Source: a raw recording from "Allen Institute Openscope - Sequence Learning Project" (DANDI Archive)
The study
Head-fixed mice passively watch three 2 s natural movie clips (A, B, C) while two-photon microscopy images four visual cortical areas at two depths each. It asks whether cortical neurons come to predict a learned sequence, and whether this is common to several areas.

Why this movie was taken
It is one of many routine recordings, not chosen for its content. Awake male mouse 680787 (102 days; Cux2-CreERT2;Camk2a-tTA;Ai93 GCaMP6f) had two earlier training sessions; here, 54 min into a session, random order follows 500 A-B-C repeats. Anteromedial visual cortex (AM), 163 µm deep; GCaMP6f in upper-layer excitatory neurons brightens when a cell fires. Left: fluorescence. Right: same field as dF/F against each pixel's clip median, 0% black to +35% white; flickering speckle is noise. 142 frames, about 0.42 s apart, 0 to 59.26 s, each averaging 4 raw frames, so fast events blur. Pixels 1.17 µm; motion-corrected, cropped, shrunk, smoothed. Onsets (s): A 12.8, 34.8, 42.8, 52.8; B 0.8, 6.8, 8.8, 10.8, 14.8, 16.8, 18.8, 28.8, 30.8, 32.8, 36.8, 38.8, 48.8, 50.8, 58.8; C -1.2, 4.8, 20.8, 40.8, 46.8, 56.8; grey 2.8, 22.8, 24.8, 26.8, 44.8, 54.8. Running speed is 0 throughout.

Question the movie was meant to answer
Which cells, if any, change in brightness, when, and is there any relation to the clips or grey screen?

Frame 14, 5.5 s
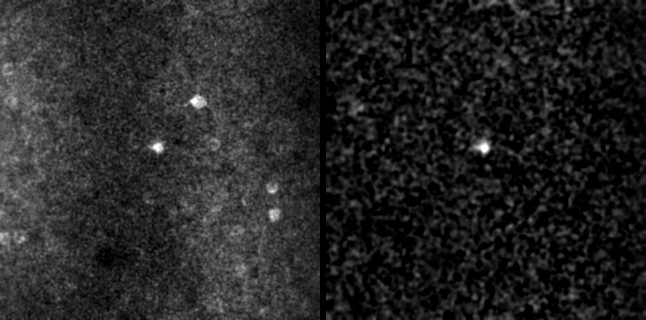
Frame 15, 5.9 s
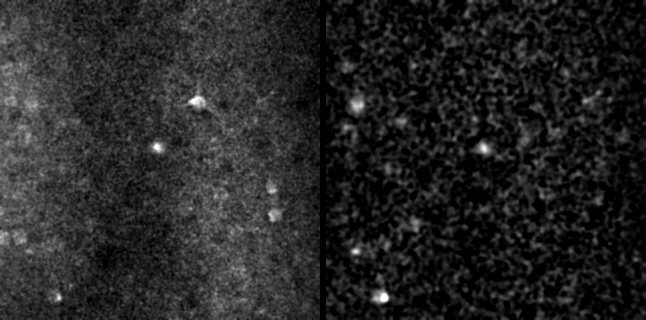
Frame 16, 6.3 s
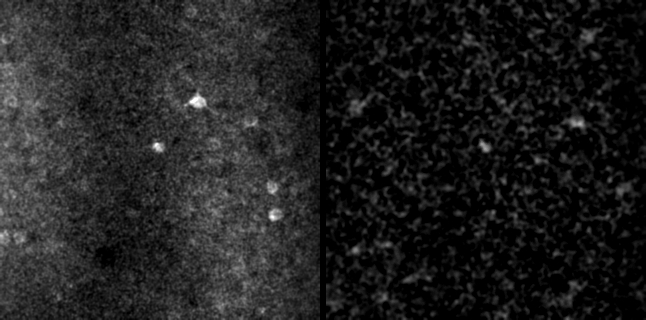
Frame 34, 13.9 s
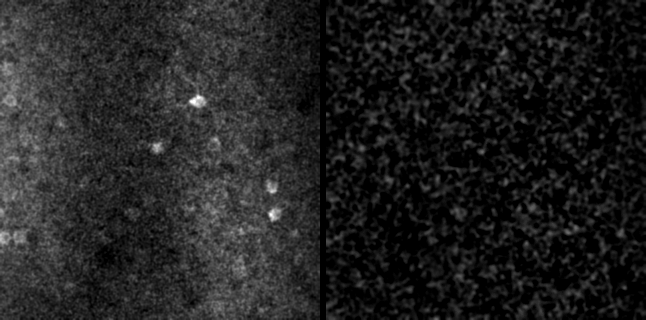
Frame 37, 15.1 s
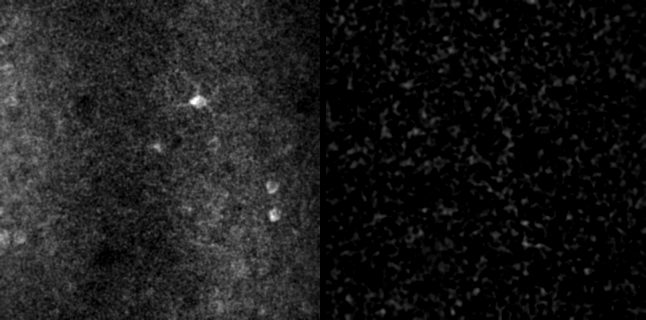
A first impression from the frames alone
More than one cell becomes active around every switch from grey to a clip. Seen: at 5.0 s a soma at the top edge and one at the lower edge flare together, followed by other cells to 6.3 s. At 28.6 to 29.0 s the brighter central cell and several spots rise. At 46.7 s the edge-pair cell fires with its arbor lit and a ring-shaped soma below the central pair rises. At 56.3 to 57.2 s two somata rise. Many switches from clip to clip show nothing. The notes dismissed each case because it began just before the clip, but the frames average about 0.42 s. If the labels mark frame starts, the 28.6, 46.7 and 56.7 s frames include 0.2 to 0.36 s of the clip. Inference: AM cells may respond to contrast or luminance returning after grey, with different cells recruited each time, or may anticipate the end of a grey slot. Against this, the patch at 27.7 s and the soma at 56.3 s begin too early for an onset response, there are only four cases, and activity also starts elsewhere.

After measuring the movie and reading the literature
Cell flashes near grey-to-clip switches: probably coincidence
In one minute of recording from a mouse's visual cortex, two or more different nerve cells lit up near all four moments when a blank screen gave way to a film clip, but four other recordings with 20 such moments showed no excess, so coincidence is the likeliest explanation.

The test this claim most needs, all grey-to-clip switches of the session at the raw frame rate with pupil size, could not be run. The test that could be run, repetition in other movies, came out against it: 20 switches in four movies gave 76 cell onsets where 95.2 were expected.

The flares themselves are real. At 4 of 4 switches two or more somata start in the switch frame or the next three, and the cells the reader named rise well above noise. The reader's timing arithmetic holds if labels mark frame starts.

In this movie onsets per grey-to-clip switch are 5, 5, 6 and 2 against 2.4 expected (p=0.014). The window was chosen knowing the finding; corrected over 29 windows, p is 0.04-0.09 depending on threshold. The contrast with clip-to-clip switches is also threshold-dependent: 13 of 19 have two or more onsets at z 9, but only 7 of 19 at z 14. That last figure favours the reader. So one minute gives a borderline excess.

Its timing does not suggest one cause. Two cells at 5.0 s start inside the clip, one at 56.3 s in grey, and the ring soma (46.8 s) and the patch at 27.7 s before their switches. The same cells fire at other times.

In the other movies, cell onsets near the switch are below chance, so a burst there, or anticipation of the end of grey, is not seen. The same mouse's two AM movies have 27 onsets against 24.0. A doubling injected into the four movies was always detected in the main window. A later rise is hinted at (p=0.059, five movies, lowest threshold) and not claimed.

Background fluorescence does follow the screen: up at 18 of 23 grey-to-clip switches (+5.4 +/- 1.4%), down at clip-to-grey, though not in every movie. Its cause is untested; neuropil is described in V1 (PMC5519560), and stray monitor light is not excluded.

Could processing have made this? Averaging four frames blurs onset by up to 0.42 s, so a cell in the switch frame cannot be placed before or after it. Raised background at 5.0-6.3 s brightens the speckle, and lit dendrites inflate raw counts at 46.7 s; both were allowed for. The one-minute excerpt, with four switches, is the main limit: it can produce such an alignment by chance.

Coincidence is likeliest (about 65%); a weak visual contribution in this session remains possible (about 25%). This concerns five one-minute movies, not AM in general.

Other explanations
1. Visual response to the clip, or to contrast or luminance returning after grey, contributing to the cell flares here (about 25%).
For: background fluorescence rises at 18 of 23 grey-to-clip switches in five movies (+5.4 +/- 1.4%), against +0.3 +/- 0.6% at clip-to-clip and -4.2 +/- 1.5% at clip-to-grey. In this movie +5.6% (p=0.035), nearly all at one switch (17.9, -0.5, 3.7, 1.4%). It is significant in 3 of 5 movies. Across all five movies cell onsets 0.8-2.5 s after the switch frame are 127 against 104.9 (p=0.059 at z 9; 0.22 at z 12).
Against: no excess of cells at the switch elsewhere; starts before the switch; background flat or mixed in two movies, including one of the same mouse and the V1 movie.
Not separated: the rise is nearly additive across bright and dim pixels, as out-of-focus fluorescence or stray monitor light would be. Unequal steps for the same clip C (+6.8, +1.4, +0.1 grey levels) argue against light alone.

2. Anticipation of the end of a grey slot (about 2%).
For: a few early starts. Against: slot order is random; onsets just before and at the switch are below chance elsewhere (0.46).

3. Arousal or pupil change (about 6%). Untested; running is 0.

4. Artefact of detection, motion, averaging or display (about 2% for the flares). See full report.

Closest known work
Nearest: PMC5519560 (opened in passages). Mouse V1 L2/3 neuropil responds to gratings after isoluminant grey more reliably than neighbouring cells. Same: diffuse onset signal with variable soma firing. Differs: V1, gratings, proper neuropil measurement.

PMC10849505 (opened in passages): V1 L2/3, trained grating sequences; one population is active about 300 ms after grey onset, another ramps towards the end of an 800 ms grey, already at baseline. Closest to the anticipation idea. Differs: fixed order and timing, V1.

PMC8397750 (opened in passages): V1 cells answer natural movies with sparse, timed episodes; 5 s of grey before each repeat. The passages read do not analyse the grey-to-movie switch.

Not opened, abstracts only: PMC12094227, ramping between images without an omission response; PMC4669454, V1 responds to luminance sooner than to contrast.

Left as new: nothing established.

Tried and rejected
- Raw blob counts: inflated, e.g. 8 'events' at 21.9 s from one arbor; replaced by soma-only counts.
- Thresholds z 9-18 and several windows: this movie always shows an excess; the other four pooled never do at the switch.
- My own statement that most clip-to-clip switches also have two or more onsets: true at z 9 (13 of 19), not at z 12 or 14 (9 and 7 of 19), so narrowed.
- More onsets at clip-to-grey switches, hinted in a check: 0.77 (CI 0.48-1.11) after cleaning.
- Later rise, 0.8-2.5 s after the switch frame: p=0.059 in five movies at z 9, weaker at higher thresholds; not claimed.
- Motion: at most 0.3 px. Light leak against neuropil: unsettled.
- Could not be run: raw frame rate, whole session, pupil.

